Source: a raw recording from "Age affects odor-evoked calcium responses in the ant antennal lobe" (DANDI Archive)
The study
The authors image the antennal lobe of living clonal raider ants (Ooceraea biroi) during odour stimulation, to ask whether odour coding differs between young, nurse-like ants (about two weeks old) and older, forager-like ants (about two months old). Ants receive five general odorants, two alarm pheromones, or the paraffin oil solvent.

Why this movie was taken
It is one of many recordings, a solvent control in a 20-day-old worker from the young group. GCaMP6s in Orco-positive olfactory sensory neurons reports calcium in their axons in the glomeruli. Right antennal lobe, two-photon; up is lateral, right is anterior. Top row: mean of 4 planes 25-70 µm deep; bottom row: mean of 4 planes 85-130 µm deep; glomeruli outside these planes are missed. Left: fluorescence, contrast set separately for each row. Right: change from the first 3 volumes (dF/F; dark grey none, brighter a rise, black a fall). 40 volumes, 1.21 s apart, 0 to 47.18 s; 0.385 µm per pixel. Paraffin oil triggered from 2.4 to 7.4 s. Planes were aligned in x and y only; depth motion and bleaching are uncorrected and can cause mottling or dimming.

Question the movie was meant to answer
Does fluorescence in the glomeruli change when solvent alone is delivered, and if so where, when, and could movement or bleaching explain it?

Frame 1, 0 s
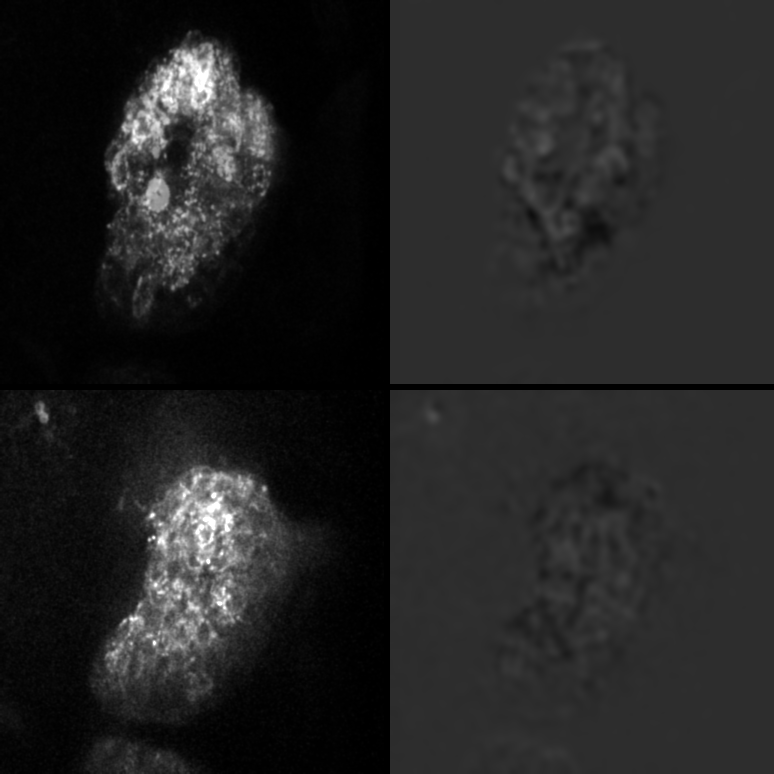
The antennal lobe is at rest, before solvent. Olfactory sensory neurons in the antenna, each generally expressing one odorant receptor with the co-receptor Orco, send axons here, and axons sharing a receptor converge on one glomerulus. Odour binding opens the receptor-Orco channel, spikes reach the terminals, calcium enters and GCaMP6s brightens, before transmitter drives projection neurons and local interneurons, which are unlabelled here. Clonal raider ants have about 500 glomeruli, so these packed axons are only part of the map.

Resting GCaMP6s outlines many glomeruli as bright rims and speckled terminals, densest laterally in the shallow planes. One compact posterior glomerulus is evenly bright, which could mean dense innervation, high expression or high resting calcium; brightness alone cannot say. The dark core probably holds tracheae or neurites without sensory axons. The separate tissue at the medial edge of the deep planes is probably the opposite lobe.

This volume helps define the baseline, so its dF/F is near zero by construction. The fine light-dark mottling, including a dark medial-anterior patch in the shallow planes, therefore shows the noise and motion floor. Paraffin oil will test whether airflow, touch or trace odour alone excites any glomerulus; a real response should fill one and follow the pulse.

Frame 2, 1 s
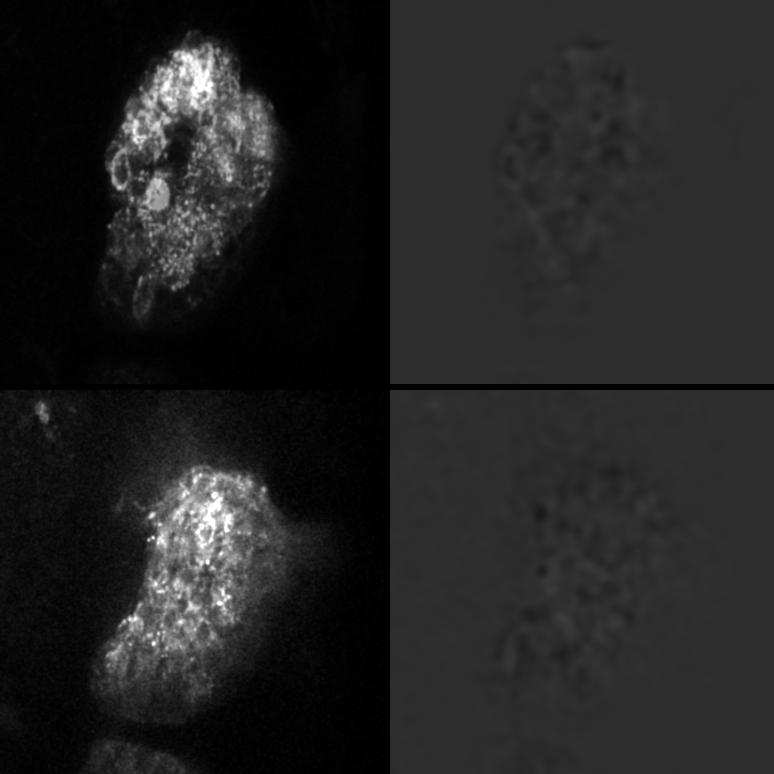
The sensory axons are still at rest, with solvent not yet triggered, and no glomerulus brightens or dims as a unit. The compact posterior glomerulus holds its level, so its terminals show no detectable change in calcium.

What changed is probably the tissue's position. In the shallow planes, a ring-shaped glomerulus at the posterior edge has become crisper, and speckled terminals now fill the medial-anterior spot that read as a fall at 0 s. Those earlier paired rises and falls have flattened. A small depth shift, perhaps from haemolymph pumping or muscle movement, would swap which terminals lie in the sampled planes; a calcium transient should instead fill a glomerulus, and GCaMP6s would usually take longer than one volume to decay.

The first volume therefore sits apart within the baseline, and motion alone can produce patches about as large as a glomerulus. Later signals must exceed that, or follow the solvent pulse, to count as sensory.

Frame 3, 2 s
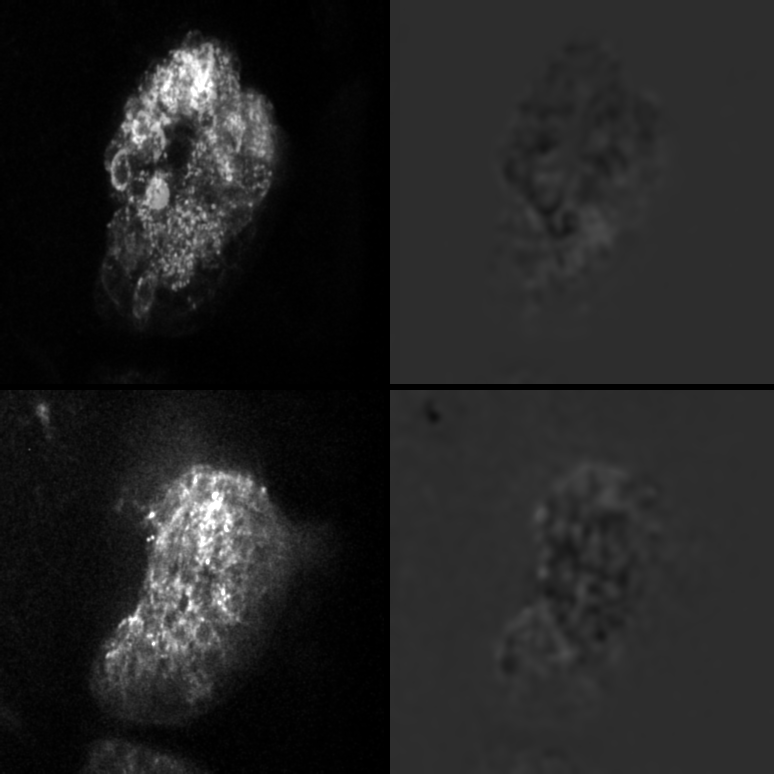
The sensory axons still show no odour-like response. The solvent is triggered only about now, and vapour must still reach the antenna, so this volume is effectively the last of the baseline. No glomerulus fills evenly with signal.

The lobe itself has probably moved again. In the deep planes, small falls through the core sit beside faint rises along the lateral and medial-posterior rims. In the shallow planes, the compact posterior glomerulus keeps its brightness but gains a dark medial edge, as expected if it shifted rather than lost calcium. A labelled speck well outside the deep lobe dims too, which also fits tissue shifting in depth.

The shallow medial-anterior patch, low at 0 s, is now slightly raised, so drift across the baseline is more likely than the first volume simply standing apart, as I suggested. Because this volume is part of the baseline, any very early response would be partly subtracted.

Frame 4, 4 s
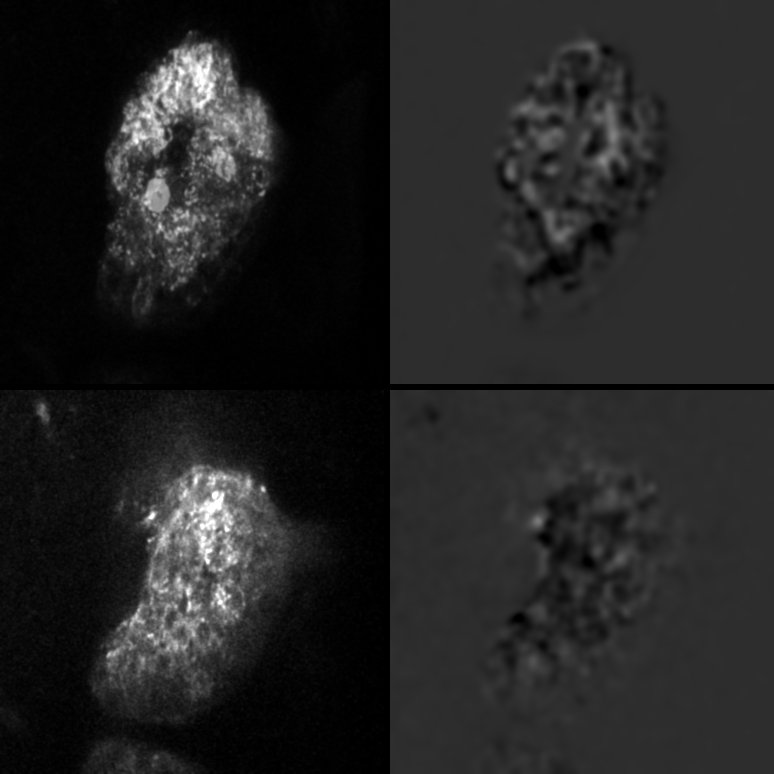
The lobe has probably moved in depth, its largest shift so far, about a second after solvent was triggered. In the shallow planes, the posterior ring-shaped glomerulus loses its crisp rim, the compact posterior one shows a broader profile, and speckled terminals along the medial-anterior side thin out. Rises lie directly against falls across the whole lobe, as expected when different terminals enter and leave the planes. The deep planes change less, mostly small falls, so the shift was probably not uniform through the tissue.

One candidate needs watching: an oval glomerulus anterior to the dark core stands out again, with a branched rise of about 25% running laterally beyond it. Its sensory axons could be admitting calcium, but the oval was equally distinct at 0 s, and the whole shallow pattern is a stronger version of the one seen then. The lobe has therefore more likely returned to a position it already held before solvent.

The timing would also suit a flinch at the airflow, but the earlier occurrence favours spontaneous movement. A rise that recurs in the same arrangement outside the pulse would further favour displacement over a solvent response.

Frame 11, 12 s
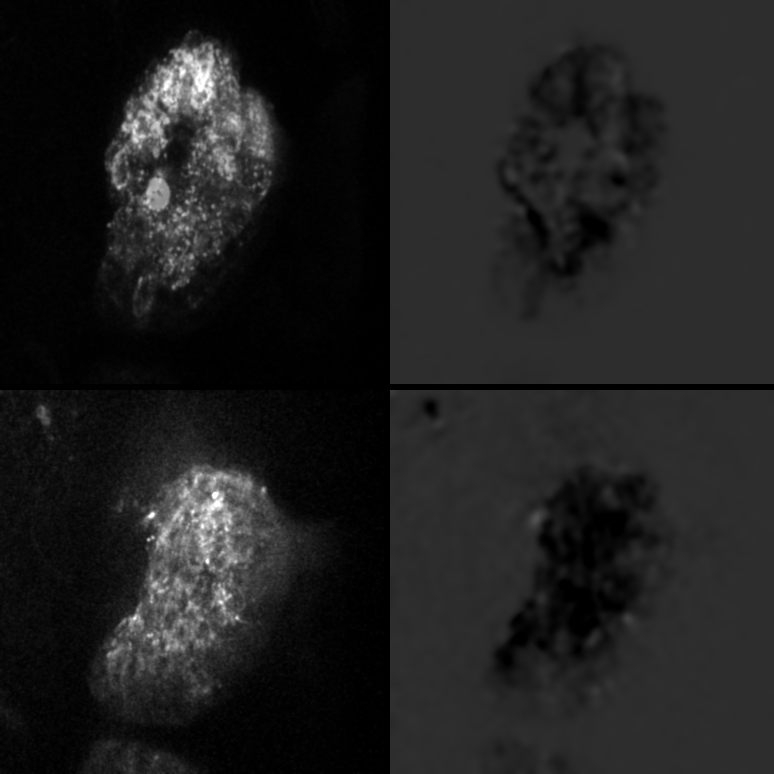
The sensory axons still give no convincing response, nearly 5 s after the solvent pulse ended. No glomerulus fills and then decays, and the compact posterior one stays bright and evenly filled, its centre within about 8% of baseline throughout.

The shallow shift at 4 s was brief: it had largely gone by 5 s and the glomeruli lay near their baseline arrangement at 6 s, while solvent was still being delivered. At 11 s much of the pattern returned, including the branched rise at the anterior oval and the medial-anterior fall, which lasts into 12 s. Vanishing during the pulse and recurring after it makes displacement likelier than a response, and a flinch at the airflow less likely.

The deep core behaves differently. Its dimming began during the pulse, reaching about 7% by 7 s, and continued while the shallow glomeruli sat near baseline, to about 17% at 12 s. Simple bleaching should be fastest from the first volume, whereas this loss speeds up, so slow depth drift may contribute. Reduced tonic firing or presynaptic inhibition of the axon terminals could also lower calcium, and the onset alone cannot exclude a solvent effect. The speck outside the lobe dimmed too, but was already falling before solvent.

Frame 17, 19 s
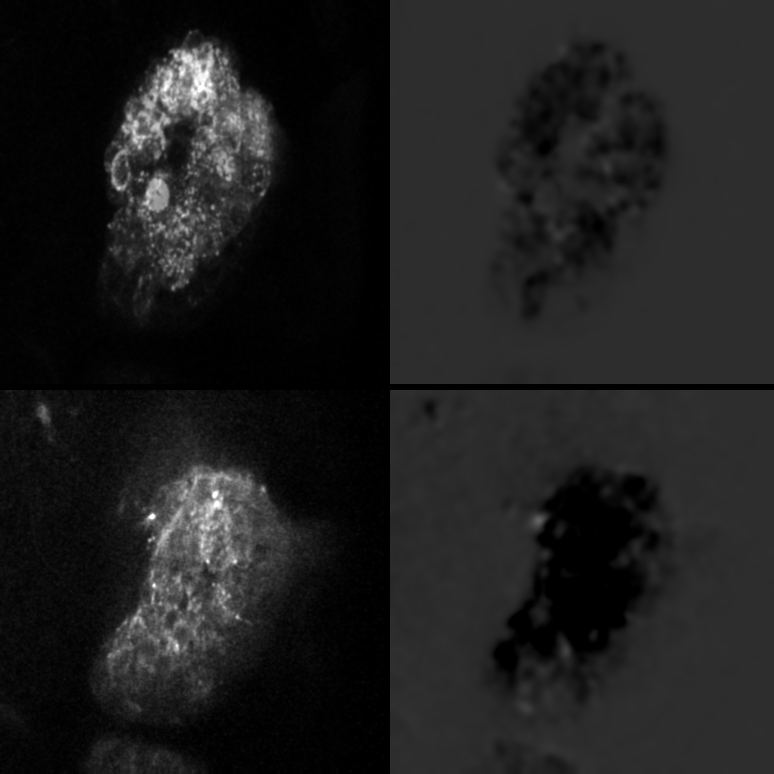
The sensory axons still show no solvent-like excitation, about 12 s after the pulse ended, while the lobe moves between more than two positions. From 13 to 16 s, and again at 18 s, a new shallow pattern appears: the lateral glomeruli and a glomerulus-sized patch posterior-lateral to the dark core fall by about 20%, while the medial-anterior terminals largely return. Between these, at 17 s, the branched rise and medial-anterior fall come back strongly; one volume later the branched region is well below baseline. Calcium decay would bring a rise back toward baseline rather than straight into an opposite pattern, so displacement fits better. The compact posterior glomerulus remains bright.

The deep planes take part too. Bright terminals on the posterior-lateral edge stand out at 17 s, disappear at 18 s and are back at 19 s. The core does not flicker with them: it keeps dimming, to about 26% below baseline at 19 s, so its loss is a separate, slower process. Dark glomerular centres stand out between labelled rims, so slow depth drift probably contributes. Bleaching may add to it, but the medial part is relatively spared, arguing against uniform loss. The outside speck has changed little since 10 s while the core darkened. Lower tonic calcium remains possible, yet solvent-driven suppression should probably be recovering by now, not deepening.

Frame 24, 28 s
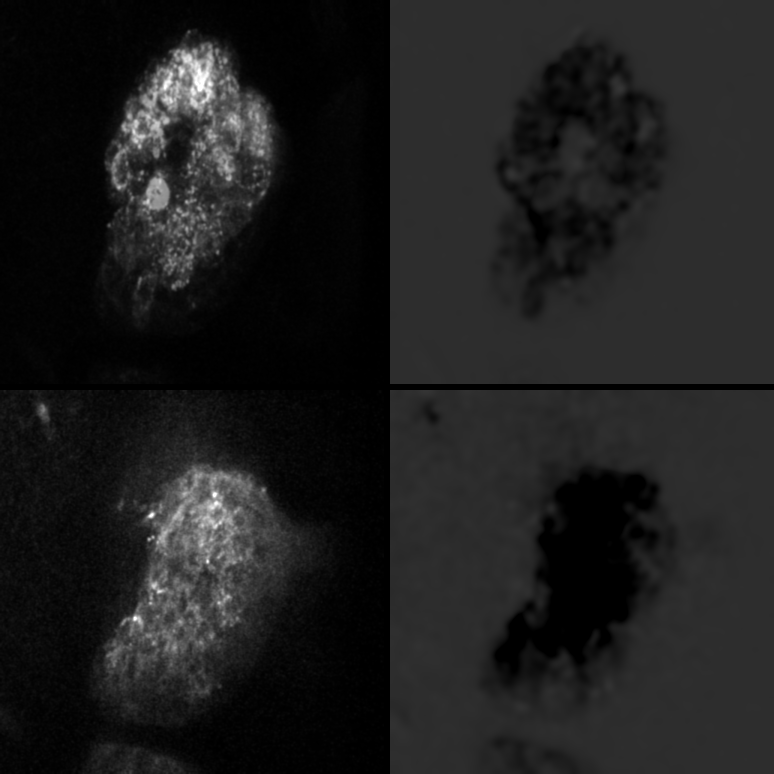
The sensory axons still show no solvent-evoked excitation, about 21 s after the pulse ended: no glomerulus fills and decays, and the compact posterior one stays evenly bright. The lobe moves, then quietens. The branched rise and medial-anterior fall recur at 21 s, the whole shallow lobe dims for a single volume at 22 s, and the fall posterior-lateral to the dark core returns at 23 s. A dip this brief and general, shared by the compact glomerulus, fits movement. From 24 to 28 s the volumes differ much less from one another.

The deep core has meanwhile stopped falling and sits about 30% below baseline without recovering. Mild falls now reach the medial part, which was relatively spared at 19 s, and the opposite lobe's edge is also down by about a quarter, so some loss is shared beyond the core and bleaching probably contributes.

The dark glomerular centres have largely blended into a finer texture, yet the deficit persists, so that particular view cannot explain it alone. Bleaching plus lasting depth displacement seems likeliest, though uneven loss with a plateau does not fit simple bleaching. Lower tonic calcium remains possible, but solvent-driven suppression would have to outlast its trigger severalfold.

Shallow falls are patchy. The posterior ring-shaped glomerulus has a weaker outline, and a dark strip follows the border medial to the compact glomerulus; both fit displaced axons better than changing calcium.

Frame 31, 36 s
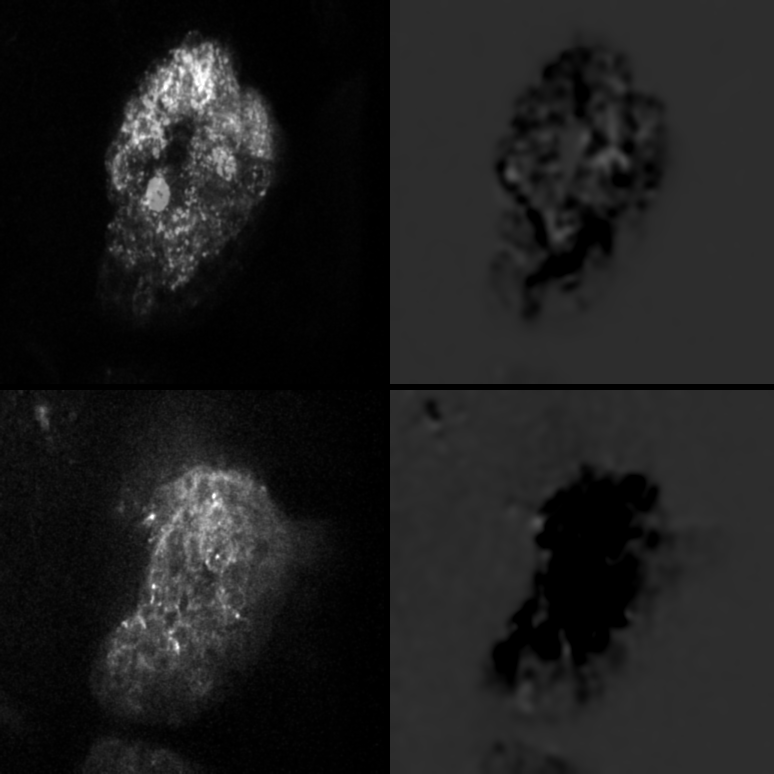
The sensory axons still show no solvent response about 29 s after the pulse. Instead, the lobe becomes restless again. The branched rise and medial-anterior fall return at 30 s nearly as strongly as at 4 s, weaken over 31-33 s, strengthen at 34 s, vanish at 35 s and are back now. At 35 s the posterior ring regains its crisp outline, the strip beside the compact glomerulus largely disappears, and the patch posterior-lateral to the dark core falls instead, the pattern seen at 13-16 s. Strong, weak and opposite versions suggest a range of depths rather than two fixed positions. Sensory calcium is an unlikely cause of such coordinated switching, in which rises turn into falls below baseline within a volume. Pumping by the foregut, which runs through the insect brain, or haemolymph pulses could drive it, but one volume per 1.21 s cannot reveal the true rhythm.

The deep planes switch as well: the bright edge terminals flicker, and labelled streaks near the medial side appear with the displaced pattern and go at 35 s. The core stays about 30% below baseline whichever position is sampled, so this rapid switching cannot explain its deficit. Bleaching plus slow drift remains likeliest, with lower tonic calcium not excluded. Faint medial-posterior rises now weaken my 28 s impression that the loss was spreading medially.

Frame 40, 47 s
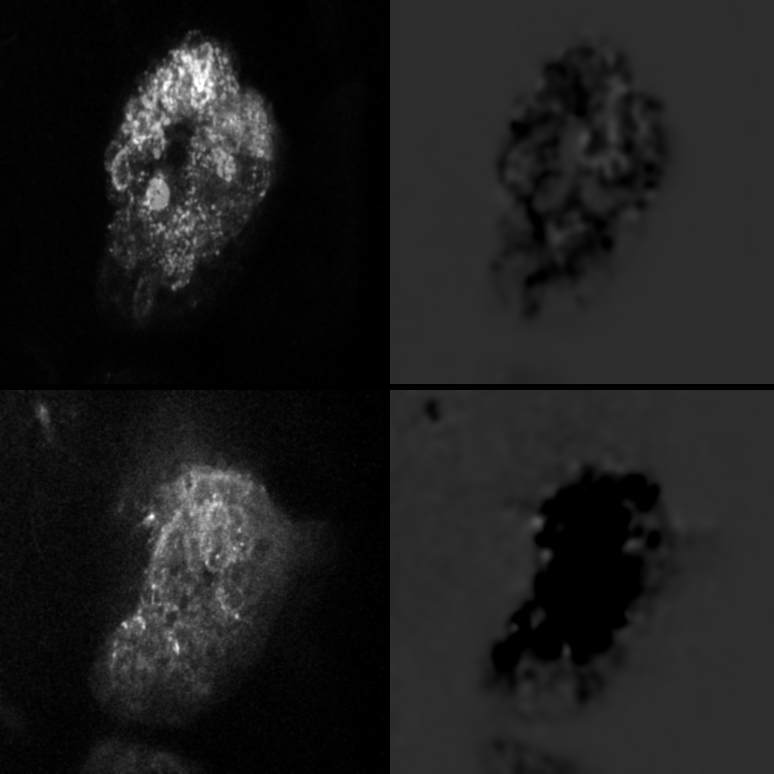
The sensory axons end the recording with no convincing solvent-evoked excitation, about 40 s after the pulse: no glomerulus has filled and decayed with it, and the compact posterior one stays bright, its centre only about 9% below baseline. The lobe is still moving. The branched rise and medial-anterior fall are present at 38 s, absent at 39 s, return by 41-42 s, are absent at 44 s and return at 45-46 s. Each time they vanish, at 39 and 44 s, the glomerulus-sized patch posterior-lateral to the dark core falls, as it did at 13-16, 18, 23 and 35 s. That fall is therefore part of a recurring position, not a separate loss of calcium in one glomerulus. The last volume lies between: the medial-anterior terminals and the posterior ring's outline have partly come back, and a weaker branched rise remains.

The deep core is still below baseline; the deep lobe as a whole has lost about 35%, and its middle about half. Its dark glomerular centres again stand out between labelled rims, supporting depth displacement, probably with bleaching; lower tonic calcium cannot be excluded. Small or brief responses, especially during the 4 s shift, or in unsampled glomeruli, could have been missed.

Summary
Orco-positive sensory neurons carry odour information from the antenna to glomeruli, where spikes admit calcium into their terminals and GCaMP6s brightens. Here those axons gave no convincing excitation. Solvent was triggered from 2.4 to 7.4 s, yet no glomerulus filled and decayed with it, and the compact posterior glomerulus stayed evenly bright, losing only about 9% by the end.

The lobe itself probably moved. One arrangement of rises and falls was weakly present at 0 s, before solvent, appeared abruptly at 4 s, was largely gone by 5 s and recurred at 11-12, 17, 21, 30, 34, 36-38, 41-42 and 45-46 s. A contrasting arrangement, with a fall posterior-lateral to the dark core, came at 13-16, 18, 23, 35, 39 and 44 s.

The deep planes dimmed from about 5 s, during the pulse, fastest at about 8-13 s. They were 17% down at 12 s, held near 30% at 22-28 s and reached about 35%, without recovering; the shallow planes lost about 15%. Some deep terminals flickered with the shallow shifts, and some bands along the kymograph's line fall in steps near 10 and 16-17 s, so displacement reaches the deep planes, but the core's loss did not follow the flicker.

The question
Partly answered. Fluorescence changed, but I saw no convincing rise tied to solvent. From 5 to 10 s no glomerulus-sized patch held a rise above about 4%. In recordings from the same ant, ethanol and 4-methyl-3-heptanone raised single deep glomeruli by more than 50% over those seconds, with rises fading over roughly 20 s or longer, so this preparation can report a response. The branched rise at the anterior oval at 4 s fell within the pulse, but its pattern was there before solvent, recurred long after and could vanish within one volume, so movement explains it better than calcium. The deep fall began during the pulse and outlasted it by 40 s. It exceeded the 15-20% loss in the same ant's odour recordings, and bleaching alone should not start slowly; displacement plus bleaching is likeliest, but timing alone cannot exclude lower tonic calcium. Small, brief or unsampled responses could be missed, and nothing here confirms that air or vapour reached the antenna. Honeybee glomeruli can respond to clean air pulses (PMC8691435), so silence was not guaranteed.

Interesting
1. Sensory terminals outline many glomeruli as rims but fill the compact posterior one. In honeybees, axons of tracts T1-T3 end in the glomerular cortex, while T4 glomeruli are filled throughout (PMC3807565), so this could mark a comparable class or unusually dense innervation. The pattern is clear; its meaning is a guess. Test with a calcium-independent axon label, tract tracing and electron microscopy.

2. The lobe moves repeatedly and revisits similar positions. Foregut pumping, haemolymph pulses or head muscles could drive this. I am fairly confident of movement, not its source. Test with faster volumes and a second, calcium-insensitive marker, while filming the mouthparts and recording muscle activity.

3. Deep axons lose signal more than shallow ones, unevenly and partly in steps. They began about 1.6 times as bright as in the same ant's two odour recordings and ended near the level at which those began, so this recording may have started at a different depth, less bleached, or with higher resting calcium. Displacement and bleaching are likeliest; falling spontaneous activity or presynaptic inhibition is possible, with low confidence. Test with no-stimulus recordings at different laser powers, three-dimensional registration, and antennal nerve silencing or GABA-receptor blockers.

